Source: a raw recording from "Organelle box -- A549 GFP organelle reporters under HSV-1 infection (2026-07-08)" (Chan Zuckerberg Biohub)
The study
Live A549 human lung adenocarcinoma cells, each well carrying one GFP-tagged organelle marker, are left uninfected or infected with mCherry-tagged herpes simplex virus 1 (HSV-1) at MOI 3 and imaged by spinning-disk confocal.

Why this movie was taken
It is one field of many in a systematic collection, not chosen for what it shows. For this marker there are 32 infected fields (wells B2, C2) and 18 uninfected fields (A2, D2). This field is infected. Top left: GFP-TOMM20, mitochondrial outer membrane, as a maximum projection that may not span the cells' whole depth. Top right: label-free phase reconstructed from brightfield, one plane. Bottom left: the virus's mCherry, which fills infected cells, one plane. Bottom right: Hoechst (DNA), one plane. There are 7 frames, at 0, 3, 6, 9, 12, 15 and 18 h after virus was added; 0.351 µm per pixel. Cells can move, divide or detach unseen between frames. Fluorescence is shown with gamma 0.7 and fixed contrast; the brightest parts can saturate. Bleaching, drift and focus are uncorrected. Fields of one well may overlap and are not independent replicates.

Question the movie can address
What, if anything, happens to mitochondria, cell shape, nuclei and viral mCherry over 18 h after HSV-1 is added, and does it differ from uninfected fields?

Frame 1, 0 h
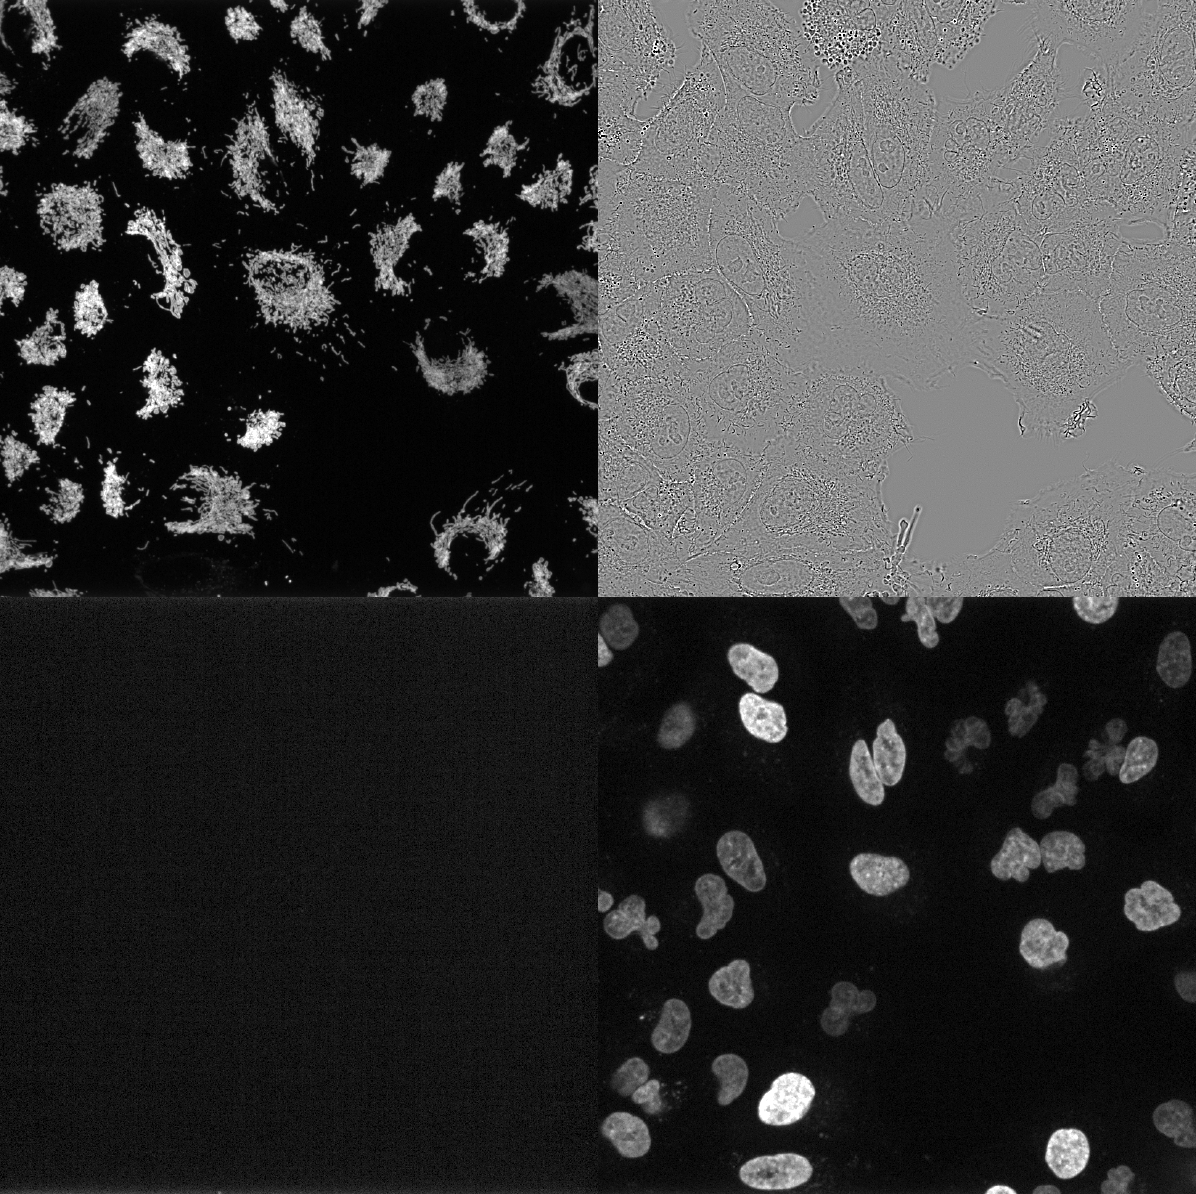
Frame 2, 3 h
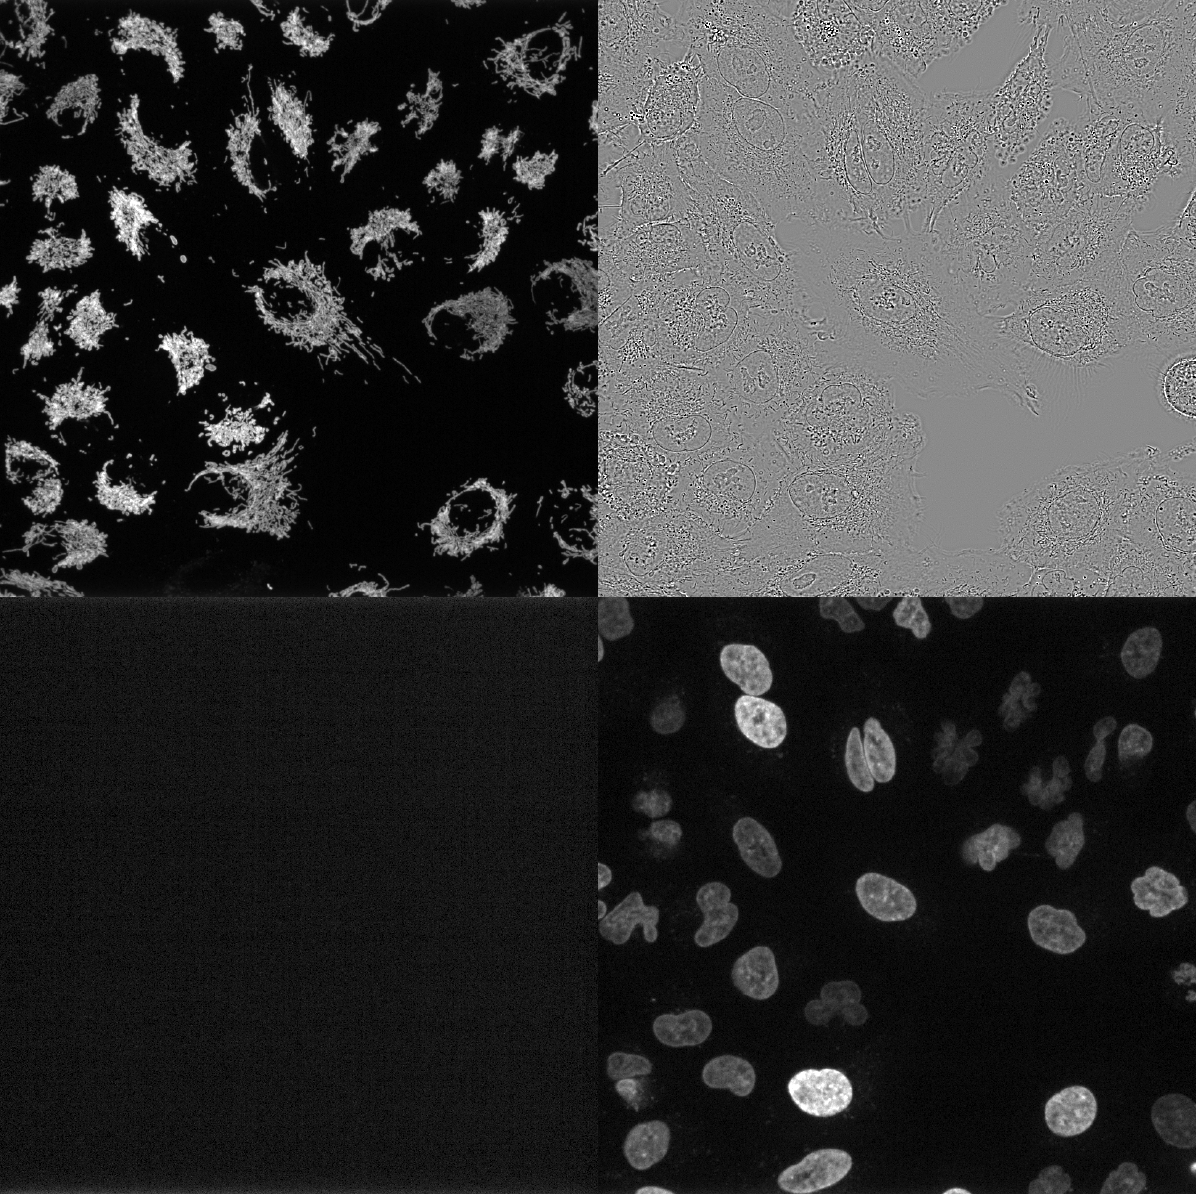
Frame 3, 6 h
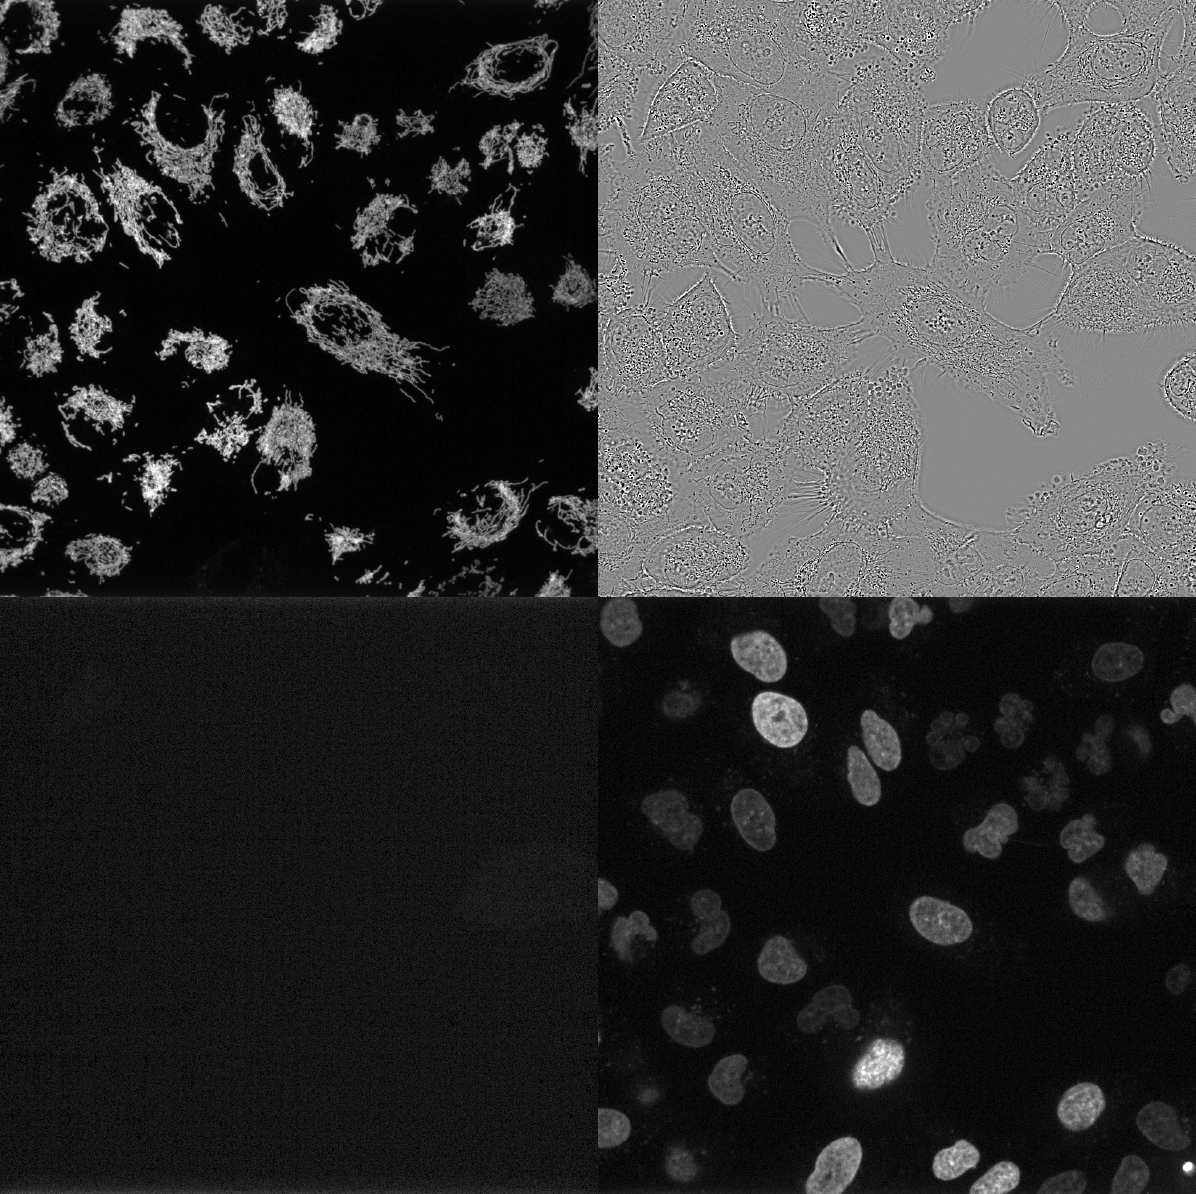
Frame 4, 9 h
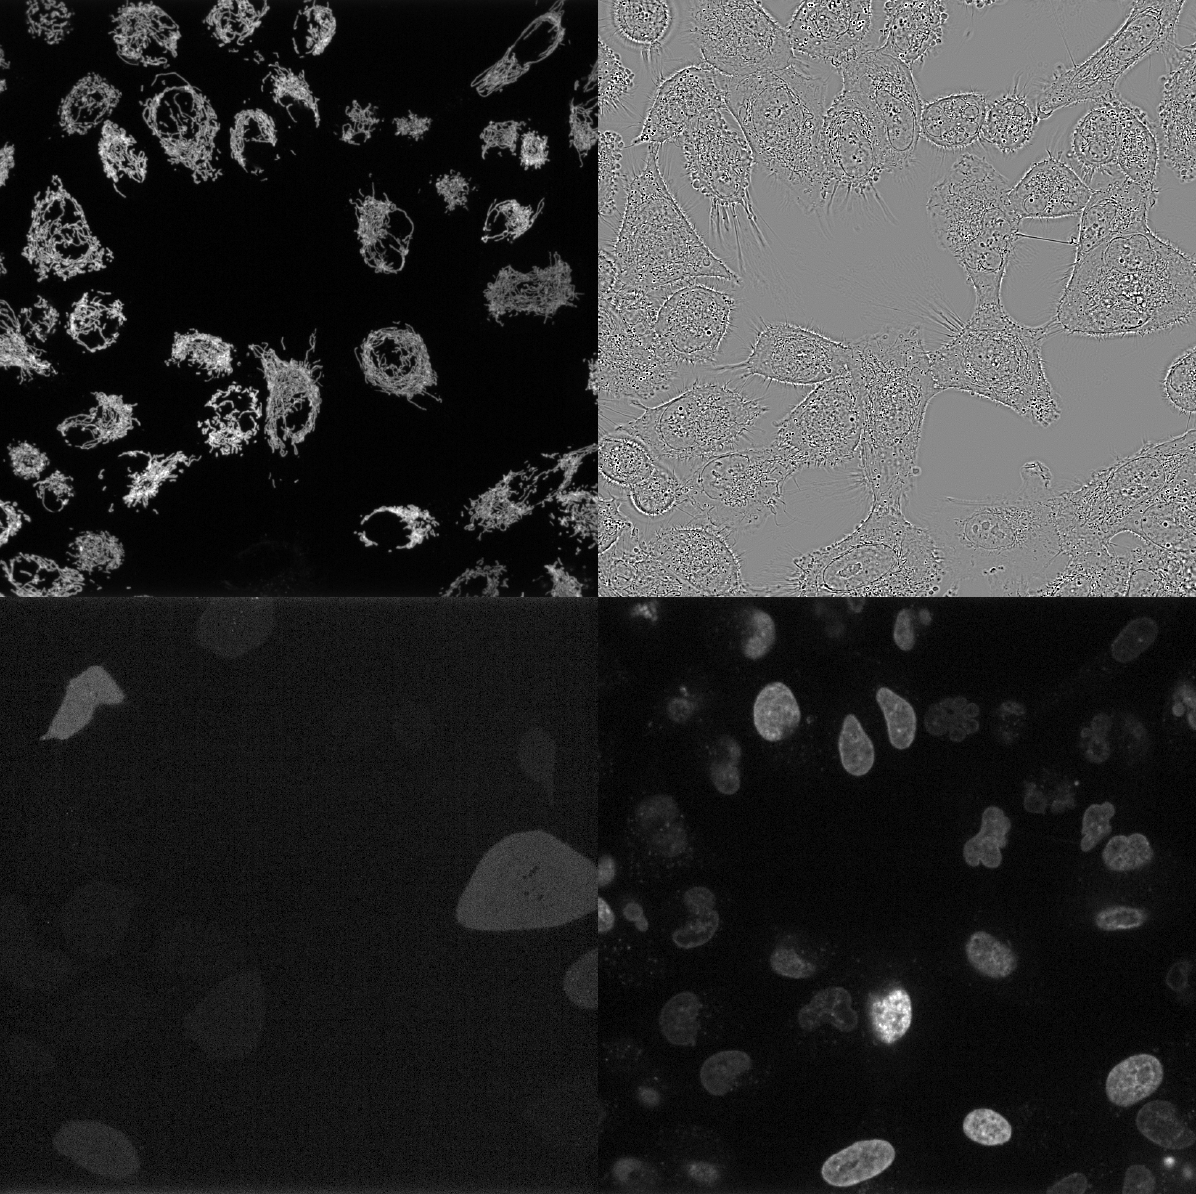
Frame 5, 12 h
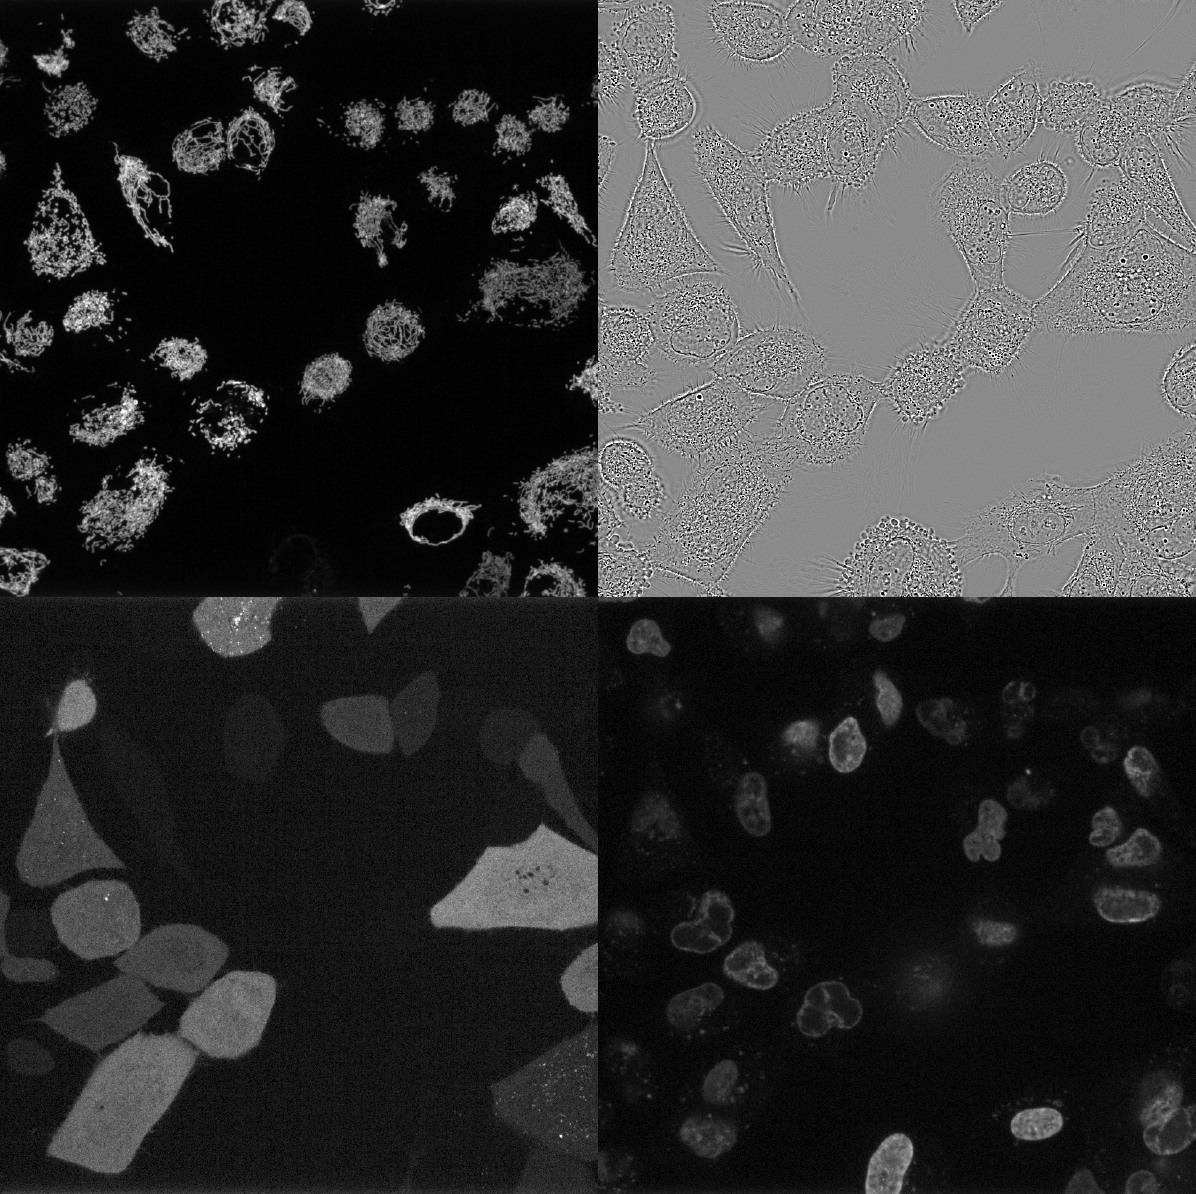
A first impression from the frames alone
Mitochondria lengthen first and shorten later, and the lengthening begins at or before detectable viral mCherry. Seen: short rods at 0 h give way to threads and open loops by 6 to 9 h, when most cells are still mCherry-dark or faint. Dispersed rods return in several positive cells at 12 to 18 h. The notes report the same order in three infected fields and not in uninfected ones. Established: infected or stressed cells can alter both mitochondrial fusion and fission. Inference: an early pro-fusion response, to viral sensing, translation stress or entry signalling, is later overridden by viral gene products. The background describes no two-phase response. The early phase could be cell-wide stress, not a direct viral effect.

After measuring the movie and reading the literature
Mitochondria lengthen, then shorten, during herpes infection
In four of four filmed fields of lung cells given herpes simplex virus, mitochondria became longer on average by about 6 to 9 hours, mostly before the virus's red label could be seen, and then returned to about their starting length; three of four uninfected fields showed no such rise, and one showed a weaker rise and fall.

The decisive tests are missing: no inactivated virus or mock inoculum, no 3D network tracing, no validated single-cell tracks, and two wells per condition. What follows is an association.

Mitochondria in these HSV-1-exposed A549 cells change shape twice. At 0 h they are mostly short rods in tufts. By 6 to 9 h many cells hold threads and wide loops; by 12 to 18 h most show short rods again. Uninfected fields viewed mainly keep the first form.

Branch length rises and returns in 4 of 4 infected fields, in the main field from 2.97 to 3.88 and back to 2.90 µm. The effect is weak in C2_5. Among controls, 3 of 4 have no such rise; A2_8 goes from 3.00 to 3.43 to 2.76, a larger rise than C2_5. The field-level contrast gives p about 0.06. Free ends separate the groups better: they fall early in 4 of 4 infected fields and hardly change in 4 of 4 controls. They do not rise later, and at 18 h infected length is not below uninfected. The second phase is a return to baseline; fragmentation is not measured.

Only 1 of 136 infected regions is mCherry-positive at 6 h, when length is already raised. Dark regions are longer than positive ones in 14 of 16 field-times; the 15 h pooled contrast is not significant. In 49 unvalidated tracks length falls from 3.63 to 2.93 µm at mCherry onset, but cells positive at 9 h were declining earlier and the 6 positive at 18 h shortened before onset. mCherry lags viral expression, so dark does not mean before infection.

Could the projection produce this? Partly. Cells round and sharpen, and adjustment leaves an early excess of about 10%. The densest regions do not show the sequence, while sparse and medium ones do. Dimming, blur and saturation do not create it. Paired tracks are only modestly different from controls, and the named cells' change is seen but not measured.

Fusion, fission, sensing, stress and viral override are untested. Nearest is PMC11045090, which already gives elongation at 8 to 12 h and, citing others, fragmentation after 18 h. PMC7948757 finds longer networks late; a preprint gives OPA1 cleavage and shorter networks at 16 h. What remains new is the rise and return in the same live fields, related to the reporter. I rate it a new case of a known kind.

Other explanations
1. Projection or cell shape (cells round, mitochondria spread over the nucleus and trace more easily): about 0.17 as the main cause; it certainly contributes. For: infected area falls to 334-428 µm² at 12-18 h, area in C2_5 already falls from 569 to 376 by 6 h, sharpness rises steadily only in infected fields, and adjustment leaves 1.11, 1.10, 1.09 at 3, 6, 9 h. Against: area is nearly unchanged to 9 h in the other 3 fields; length falls while sharpness still rises; the 0.2-0.4 density bin keeps the cycle (infected 3.69, 4.35, 3.34 at 0, 6, 18 h; uninfected 3.58, 3.78, 3.16).
2. Bleaching, saturation or focus: about 0.03. Dimming 9 h frames to 18 h level leaves 3.86, 3.78, 3.45, 4.05; blurring 0 h frames gives 3.03, 3.07, 3.12, 3.41, so neither makes the change.
3. Inoculum, medium or well effect and not virus: about 0.2 for the early phase. Two infected wells agree, but no inactivated virus was filmed, and A2_8 shows that uninfected fields can drift.
4. Cell-wide stress hyperfusion: about 0.3 as trigger; precedent in abstracts, untested.
5. RIG-I/MAVS signalling (suggested in PMC7948757) or mtDNA stress: about 0.3; untested.
6. Microtubule rearrangement: about 0.2; untested. Causes 4-6 can overlap.

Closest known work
PMC11045090 (opened): nearest. HSV-1 in MEF and Vero; mitochondria lengthen (SBF-SEM 2.0 µm uninfected, 2.8 at 8 h, 2.9 at 12 h), and its discussion, citing others, says they are fragmented after 18 h. Same order. Differs: separate fixed populations, other cells, later shortening. Left as new: a rise and return in the same live A549 fields, related to each cell region's reporter.
PMC9262197 (opened): U2OS, infected mitochondria more elongated and branched, early or late stage. Same early direction; no return to short rods in the passages read.
PMC7948757 (opened): TOM20 in HFF with a timestamp virus; longer networks at late stages 3-4, opposite to shortening with mCherry here; suggests RIG-I/MAVS.
PMC8609356 (opened): fragmentation and greater sphericity in infected human cells; notes hyperfusion through UL12.5 in a mouse model. Endpoints, not a sequence.
PMC13585023 (opened; preprint): L- to S-OPA1 from 6 h, MFN2 loss late, shorter networks at 16 h. Could explain the late phase; no early lengthening in the passages read.
PMC11369692 (opened): live MEF mitochondria with HSV-1; volume and reporters, not length.
PMC13336329 (not opened; abstract only): review of stress-induced hyperfusion.

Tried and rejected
Median component length, junction density and sharpness do not follow the two-phase sequence. Free-end density supports lengthening but not late breakage. Boxes on the two named cells fail to measure what the eye sees. Dimming, blur and brightening were tested as causes and rejected. Automatic tracks are unvalidated; paired from 0 h, infected 0 to 9 h went 2.93 to 3.57 (22 tracks, p 0.03) and uninfected 2.78 to 3.12 (40 tracks, p 0.44), a modest difference. Matching on high density does not reproduce the sequence. In the brightest branches the late return is small (infected 2.92, 3.29, 3.03 at 0, 6, 18 h).

